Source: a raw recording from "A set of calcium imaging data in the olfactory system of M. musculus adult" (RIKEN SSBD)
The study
In vivo two-photon GCaMP imaging at several levels of the adult mouse olfactory system, from sensory neurons to mitral/tufted cells, comparing activity during nasal airflow (natural breathing, artificial sniffing or continuous flow) and during odors at several dilutions.

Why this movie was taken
It is one trial of a series with guaiacol or acetophenone under periodic or continuous airflow. It was not chosen for what it shows and may be uneventful. Here the labels indicate acetophenone 1:100 with periodic airflow, one artificial sniff per 0.6 s. The signal is from mitral/tufted cells, inferred to be dendrites in glomeruli; GCaMP variant not recorded. Both panels show the same 509 x 24 µm strip (0.66 µm per pixel, enlarged 3x). Top, gray: fluorescence. Bottom: dF/F against the mean of 47-52 s, 4 µm blur (black no change, red +30%, yellow +80%, white +150% or more, blue -25%, cyan -50%). 207 frames, 0.106 s apart, each the mean of 3 scans, cover 47.0-68.8 s of a 76 s recording. Odor onset, about 54 s, is inferred from other sampled trials, not recorded; offset is unknown. There is no breathing trace and no motion or bleaching correction, so tissue shifts can also produce colour.

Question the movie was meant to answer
Does fluorescence along the strip change with periodic airflow or around the inferred odor time, and if so where, when and in which direction?

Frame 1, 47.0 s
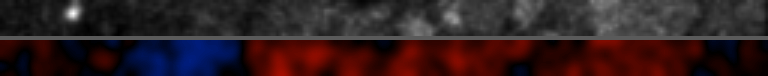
Mitral and tufted cells, the output neurons of the olfactory bulb, each send an apical dendrite into a glomerulus, where its tuft receives glutamate from sensory axons that share one odorant receptor. Firing and synaptic input let calcium into the tuft, and GCaMP reports it, slowed and summed over many branches. Periglomerular and short-axon cells inhibit the same tufts, so a glomerulus can be driven up or down. In other work, sensory neurons also respond to airflow itself, mainly through their sensitivity to pressure [PMC8007577], so each artificial sniff can pace the bulb without odor. Acetophenone, expected near 54 s, will test which glomeruli add an odor response to that rhythm.

For now the tissue is in its presumed pre-odor state, and calcium is not uniform along it. A stretch of about 80 µm, near the compact bright spot, sits modestly below its own baseline average, while most of the neighbouring 300 µm of brighter neuropil sits about 10% above. Mouse glomeruli are typically just under 80 µm across [PMC12686850], so the low stretch could be one glomerulus and the raised one several, at different points of the sniff cycle. One frame cannot separate that from noise or tissue shift. The bright spot, roughly 10 µm across, could be a soma or a thick dendrite, and is near its baseline.

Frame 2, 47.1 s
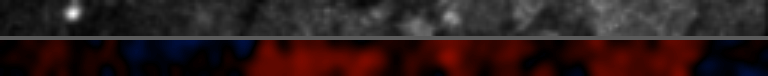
The low-calcium patch beside the bright spot is returning toward its baseline: within 0.1 s, about a sixth of a sniff cycle, most of its roughly 80 µm loses the deficit, leaving only a faint remnant. Because so much of the patch recovers together, its dendrites may share a drive, such as sensory input arriving with the next sniff or periglomerular inhibition letting go. GCaMP can brighten this quickly as calcium enters. But the step is only about 6% of a dim signal, and a single step is not yet a rhythm.

The brighter neuropil beyond it stays modestly raised in largely the same places, which makes frame-by-frame noise a less likely source of that pattern. Slow GCaMP decay, or activity continuing over both frames, could sustain it. The bright spot has not moved, arguing against a large sideways shift, though a change in depth remains possible. A repeat about 0.6 s later would favour sniff-paced activity.

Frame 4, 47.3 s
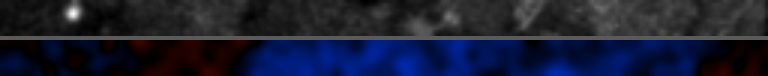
The mitral and tufted dendrites in the broad neuropil stretch are losing calcium together: within about 0.2 s, roughly 300 µm goes from modestly above its baseline, through near baseline, to modestly below it. The raised state was therefore a short phase, not a lasting level. Meanwhile the patch beside the bright spot overshoots its recovery and sits slightly above baseline, having crossed over before the broad stretch reached its low.

The border between the two domains stays put while their signs reverse, as expected if neighbouring glomeruli follow the airflow at different phases. Probably excitation is ending in the broad stretch, with calcium being cleared and periglomerular inhibition perhaps speeding the fall, while input reaches the other patch later in the cycle. The fall is quick for GCaMP decay but plausible for a faster variant. The bright spot holds its place, though a small depth shift could also dim some structures and brighten others. A return of the raised state near 47.6-47.7 s would fit a 0.6 s sniff rhythm.

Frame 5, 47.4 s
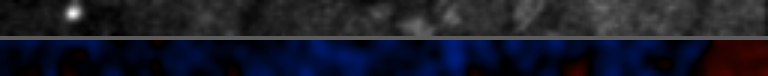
The mitral and tufted dendrites of the broad stretch are regaining calcium: most of it is still below its baseline, but by less than 0.1 s ago, and parts are almost back. The trough was therefore brief, as expected if inhibition is easing or the next sniff's sensory input is beginning to arrive. The patch beside the bright spot goes the other way, losing its small excess and ending near or slightly below baseline. The border between the two domains has almost vanished, so it marked a difference in timing or direction rather than a fixed difference in level.

At the end of the strip farthest from the bright spot, about 45 µm of neuropil fills in to modestly above baseline, perhaps part of another glomerulus at its own phase. The bright spot holds its place, but a streak in the bright neuropil looks less distinct, so a small depth shift could contribute. No full sniff cycle has yet been seen.

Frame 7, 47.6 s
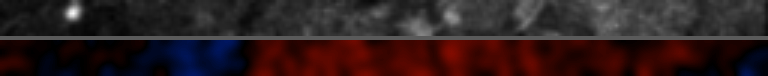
The mitral and tufted dendrites of the broad stretch are back in a high-calcium state, about 0.6 s after it was first seen, as a sniff-paced input would predict. Roughly 300 µm of neuropil climbs from below to modestly above its baseline within 0.2 s, starting patchily and strongest near the domain border and around a bright structure, then becoming nearly continuous. Probably the next sniff is exciting several sets of sensory axons, whose glutamate drives calcium into these tufts.

The patch beside the bright spot stays below baseline, restoring the border where it was at 47.0 s. Its dendrites may be inhibited by periglomerular cells while their neighbours are excited, or simply receive input later. The far end also falls, to near or slightly below baseline.

One repeat is not yet a rhythm. The streak also sharpens again, so tissue moving in depth with the animal's breathing or pulse could mimic part of this cycle.

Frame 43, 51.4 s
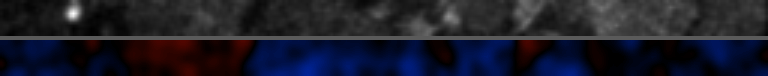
The mitral and tufted dendrites are still cycling about once per 0.6 s at a similar modest size, so the drive seems steady and nothing yet resembles an odor response. In the latest cycle, most of the broad stretch goes from its low at 50.9 s to clearly raised by 51.1-51.2 s, then is largely below baseline again at 51.4 s. Its highs at 47.0, 47.6 and 51.2 s fit whole numbers of 0.6 s sniffs.

Three domains take turns: the far end is raised at 50.9-51.0 s, the broad stretch next, and the patch beside the bright spot at 51.3-51.4 s. Sensory input probably reaches their glomeruli at different delays, with local inhibition possibly shaping each phase. Because the baseline averages several sniffs, a dip below it does not itself show inhibition.

In trials of the same strip under continuous airflow, this rhythm is absent, so it depends on the pulsed air rather than on the heartbeat. The tissue moves sideways by less than 0.3 µm, though a sniff-locked shift in depth is not excluded.

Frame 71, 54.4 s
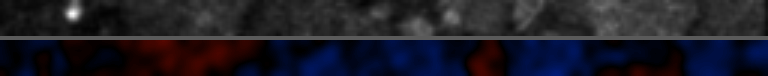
The mitral and tufted dendrites are still following the sniffs, with no clear acetophenone response around its inferred onset. The present state closely resembles that at 51.4 s, five 0.6 s cycles earlier: the patch beside the bright spot is modestly raised while most of the broad stretch is low. The order also holds: the far end rises at 53.9-54.0 s, the broad stretch peaks near 54.2 s, and the patch recovers by 54.4 s. Such stable delays suggest an unchanged airflow drive.

The broad stretch probably contains several glomeruli. About 70 µm of its brightest neuropil, nearest the far end, is still low at 54.1 s when the rest has risen, and is only slightly raised by 54.2-54.3 s.

Odor may not yet have reached the epithelium, or its effect may be too small or too slow to show. Over the whole pre-odor period the streak does not sharpen when calcium is high; if anything it is slightly sharper at the lows. Tissue motion therefore does not easily explain the cycle, although small depth shifts remain possible.

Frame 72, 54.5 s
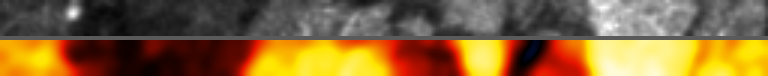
Several groups of mitral and tufted dendrites now take up calcium almost together, the first likely acetophenone response. Within about 0.1 s, sections 30-100 µm wide go from near or below baseline to about +80% or more, far beyond the sniff-paced swings. The 70 µm of brightest neuropil, nearest the far end, rises most, exceeding +100%. By the earlier rhythm, the broad stretch should be at its low now, while the far end is due to rise. Odor has therefore probably brought the broad stretch forward in the sniff, into step with the far end, as many sensory axons release glutamate at once.

The response is selective: the patch beside the bright spot stays near baseline to slightly raised, while neuropil on the spot's other side brightens strongly. The sharp borders support the earlier guess that the broad stretch contains several glomeruli, with receptors of differing acetophenone sensitivity.

The bright spot keeps its place, so motion cannot easily explain gains this large. The small dip at the streak, however, may be a local tissue shift.

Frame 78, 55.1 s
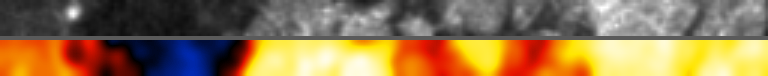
Acetophenone is now driving the mitral and tufted dendrites in sniff-paced pulses on a raised calcium level. The responding glomeruli peak at 54.6-54.7 s, with the brightest neuropil around +150%, and sag by 55.0 s. The far end falls furthest, from near +100% to about +40%, then rebounds by 55.1 s along with the broad stretch near the domain border. That is one 0.6 s sniff after the first surge, so each sniff probably delivers a fresh pulse of glutamate that GCaMP only partly clears. The brightest neuropil shows no such rebound and has begun a steady decline, to about +125%, and neuropil on the bright spot's other side also keeps falling.

The middle and outer part of the patch beside the bright spot instead sinks to about -10%, and to about -17% at its lowest, when its earlier rhythm predicted a high at 55.0 s. Probably periglomerular and short-axon cells, recruited by the active glomeruli, suppress it, though reduced sensory input is possible. The structures hold their places, making motion an unlikely cause. The dip at the streak vanished within 0.1 s.

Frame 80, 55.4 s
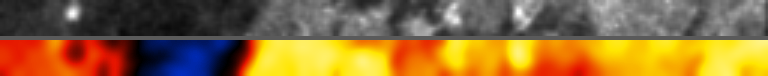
The responding mitral and tufted dendrites are coming off their second odor pulse, but calcium has not cleared. The broad stretch near the domain border and the far end both crest near +120% at 55.3 s and ease together to about +95%. The brightest neuropil, which had no second pulse, falls from about +125% to +70-75% within 0.2 s. Glutamate release is probably waning between sniffs while GCaMP and remaining activity hold the level up. The earlier airflow rhythm would put the broad stretch near its high now, so odor seems to drive it earlier in each sniff, perhaps because stronger input reaches threshold sooner.

Between these glomeruli, two compact structures about 10 µm wide brighten by 55.3 s and stay bright while nearby neuropil dims. They could be somata or thick dendrites, or tissue shifting in depth.

The outer patch stays at about -10%, with its lowest part near -18%, outlasting a brief dip, but its edge toward the bright spot recovers. Neuropil on the spot's other side keeps declining without a second pulse.

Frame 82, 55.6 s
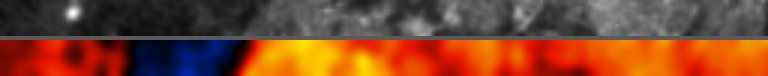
The responding mitral and tufted dendrites have reached a low between odor pulses, with calcium still well above baseline. The brightest neuropil slips from about +75% to +50%. The far end and the broad stretch near the domain border fall in step, but the far end falls further, from about +95% to +50% against +60% for the broad stretch, so calcium clears faster there or its input stops more completely. Glutamate release has probably paused between sniffs while calcium is cleared. If sniffs still pace the response, a third pulse should begin near 55.7 s.

The two compact structures now fade too, one by 55.5 s and the other by 55.6 s, without moving. They therefore lag the surrounding neuropil rather than stay active, as somata or thick dendrites might, though a depth shift remains possible.

The outer patch stays near -10% as its neighbours decline, so its suppression outlasts individual pulses, perhaps through sustained inhibition. Beyond the bright spot, the outermost neuropil decays to about +15%, still without a second pulse; its drive may have adapted or been inhibited.

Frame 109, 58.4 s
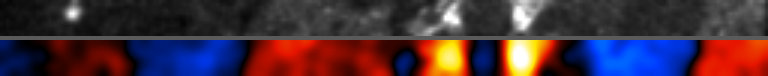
The mitral and tufted dendrites have moved from a broad odor response to a sparser, divided pattern. The 70 µm of brightest neuropil has swung from about +50% to -20 to -30% and stays there throughout a sniff, so its tufts have almost lost their pulses. Probably their sensory axons have adapted, as in other work on prolonged odor [PMC4585128], or periglomerular inhibition is holding the tufts down. Odor offset is unlikely, because the adjacent far end still pulses, from baseline at 58.0 s to about +90% at 58.2 s.

The broad stretch near the domain border pulses in step with the far end, instead of 0.2 s behind it as before odor. Its peaks have shrunk from about +105% to +55% and it now clears to near baseline between sniffs, so the raised level was transient. The outer patch remains near -15%.

The two compact structures are now far brighter, at about +100% and +150% or more, amid dim surroundings. They pulse about 0.1 s behind the neuropil, and one has a visible branch, favouring somata or thick dendrites with slower calcium clearance. The bright spot is unmoved, and the opposite changes among neighbours make a uniform tissue shift unlikely.

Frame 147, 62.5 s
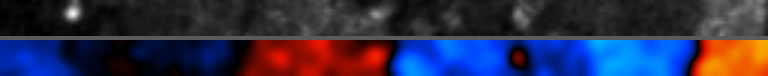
Acetophenone delivery has probably ended, and the mitral and tufted dendrites have entered a different, airflow-paced state. The tenth odor pulse peaks at 60.0-60.1 s; the next fails in every responding domain, and by 60.8 s the far end and broad stretch are at about -18%. In other trials of this series odor pulses also stop about 6 s after onset. With continuous airflow the far end then stays silent, so its later pulses need pulsed air.

Here it restarts at 60.9-61.0 s and grows to about +140%, well above its odor pulses, while the broad stretch near the domain border recovers to +45% just behind it. These pulses come about 0.4 s later (or 0.2 s earlier) in the sniff than the odor pulses. The outer patch keeps its timing through the gap, so a skipped sniff is unlikely. Odor lingering in the nose or a change in excitability could explain the new pulses. In other work, glomerular patterns after odor oppose those during it [PMC13066794].

The compact structures lose their pulses and decay, one below baseline and the other to near it. Roughly 200 µm between the active domains stays low, with the brightest neuropil near -35%. The outer patch has partly recovered, to about -5%, and pulses more clearly.

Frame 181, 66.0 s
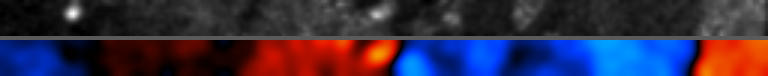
The mitral and tufted dendrites hold the same two-domain pattern, about 5.5 s after odor delivery probably ended, so the after-effect is long. The far end still pulses, now from about +25% to +120% after peaking above +140%, and is only slightly ahead of the broad stretch near the domain border, which goes from near baseline to about +65%. This remains well above the pre-odor rhythm. Slowly clearing odor in the nose or lasting excitability could sustain it; the movie cannot separate them.

The outer patch has now recovered from suppression. It sits near baseline and rises weakly, to perhaps +15%, when the broad stretch peaks. Before odor it was high when that stretch was low, yet the patch still peaks at its old point in the sniff; it is the broad stretch and far end that have moved to meet it. Local inhibition of the patch has probably eased, letting its airflow drive show again.

The 200 µm between the active domains stays low, with brightest neuropil still near -35%, and the second compact structure has lost its remaining excess. Neuropil beyond the bright spot is also steady near -15%. Bleaching is an unlikely cause, because the bright spot keeps its brightness. A compact structure at the active stretch's inner edge now stays raised between pulses, possibly from slower calcium clearance or a small depth shift.

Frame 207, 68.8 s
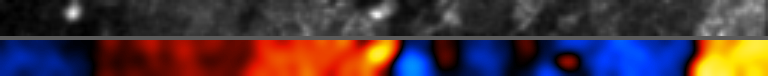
Two groups of mitral and tufted dendrites still pulse strongly with each sniff at 68.8 s, about 8 s after odor delivery probably ended, so the after-effect fades slowly. The far end runs from about +90% at 68.2 s to near baseline at 68.6 s and back to +80% or more by 68.8 s. Its peaks are lower than at 66.0 s, and this 0.6 s cycle clears calcium more fully. The broad stretch near the domain border peaks about 0.1 s later, near +50%.

The patch beside the bright spot now pulses from baseline to about +20-25%, roughly with the broad stretch. This exceeds its pre-odor swing of about 10%, as expected if inhibition has relaxed and its airflow input is felt more strongly.

The stretch between the domains remains low, but its brightest neuropil has regained small sniff-paced pulses, reaching -17% at 68.3 s from lows near -35%. A compact structure there reaches about +20% roughly 0.1 s after the far end, perhaps a lagging soma or dendrite. Two other structures brighten at 68.6-68.7 s while changing shape slightly, so a small depth shift may explain those.

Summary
Mitral and tufted cells receive glutamate from sensory axons in their glomeruli, and local interneurons shape their activity. Calcium in their dendrites reports the result. Before odor (47.0-54.4 s), dendrites cycled by about 10% once per 0.6 s artificial sniff. The far end led, the broad stretch followed about 0.2 s later and the patch beside the bright spot came last, as if airflow input arrived at different delays.

At about 54.5 s, the inferred arrival of acetophenone drove several glomerulus-sized groups to +80-150%. The far end and the broad stretch near the domain border then fired ten sniff-paced pulses in step, while the patch's outer part sank to about -10 to -15%, probably through lateral inhibition. The brightest neuropil fell below baseline within about 2.5 s, while two compact structures came to pulse strongly. Near 60.5 s, six seconds after onset, these odor pulses stopped everywhere, probably because odor ended. From 60.9 s the far end, and more weakly the broad stretch, resumed large pulses at a different point in the sniff. These were fading but present at 68.8 s, when the patch had recovered.

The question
Yes, fluorescence changes with both, but stimulus times are inferred. Before odor, small swings repeat at 0.60 s (47.0, 47.6 and 51.2 s highs). They are absent from trials of the same strip with continuous airflow, so they depend on pulsed air, although sniff-locked motion in depth could contribute. A much larger change begins near 54.5 s. It is upward at the far end, in the brightest neuropil, in much of the broad stretch and beyond the bright spot; the outer patch turns downward by 55.0 s. The brightest neuropil is below baseline by 58.4 s. At 60.4-60.9 s the far end and broad stretch drop below baseline and the compact structures decay. Afterwards only the far end and the broad stretch near the border pulse strongly. The timing, selectivity, opposite signs and recurrence in a repeat trial favour a real odor response followed by an odor-dependent after-effect.

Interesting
1. After odor, the far end pulses harder (to about +140%) than during it (about +90-120%), and about 0.4 s later (or 0.2 s earlier) in the sniff. The patch keeps its timing, so a skipped sniff is unlikely. With continuous airflow the far end instead falls to about -25% and is silent, and after guaiacol its pulses shrink and keep their earlier phase. Odor held in the nose and released by airflow, or altered excitability, could explain this. The change is clear and repeats in a second trial; its cause is uncertain. Measure odor in the nose with a photoionisation detector and image sensory axons after offset.

2. Adjacent neuropil domains start together but diverge: the brightest goes from about +150% to -35% while the far end keeps pulsing. Sensory adaptation, which explains habituation to longer odors in other work [PMC4585128], presynaptic inhibition or lateral inhibition might differ between glomeruli. I am confident of the divergence, not the mechanism. Image sensory-axon release alongside the tufts, vary concentration and block GABA-B receptors.

3. The patch is first suppressed, then recovers to pulses of up to +25%, larger than before odor. It comes to pulse with the broad stretch only because that stretch changes its timing; the patch peaks at the same point in the sniff throughout. Easing inhibition could unmask its airflow input. Confidence is moderate, because the pulses are small. Repeat with motion correction and odor-free trials, and silence periglomerular cells.

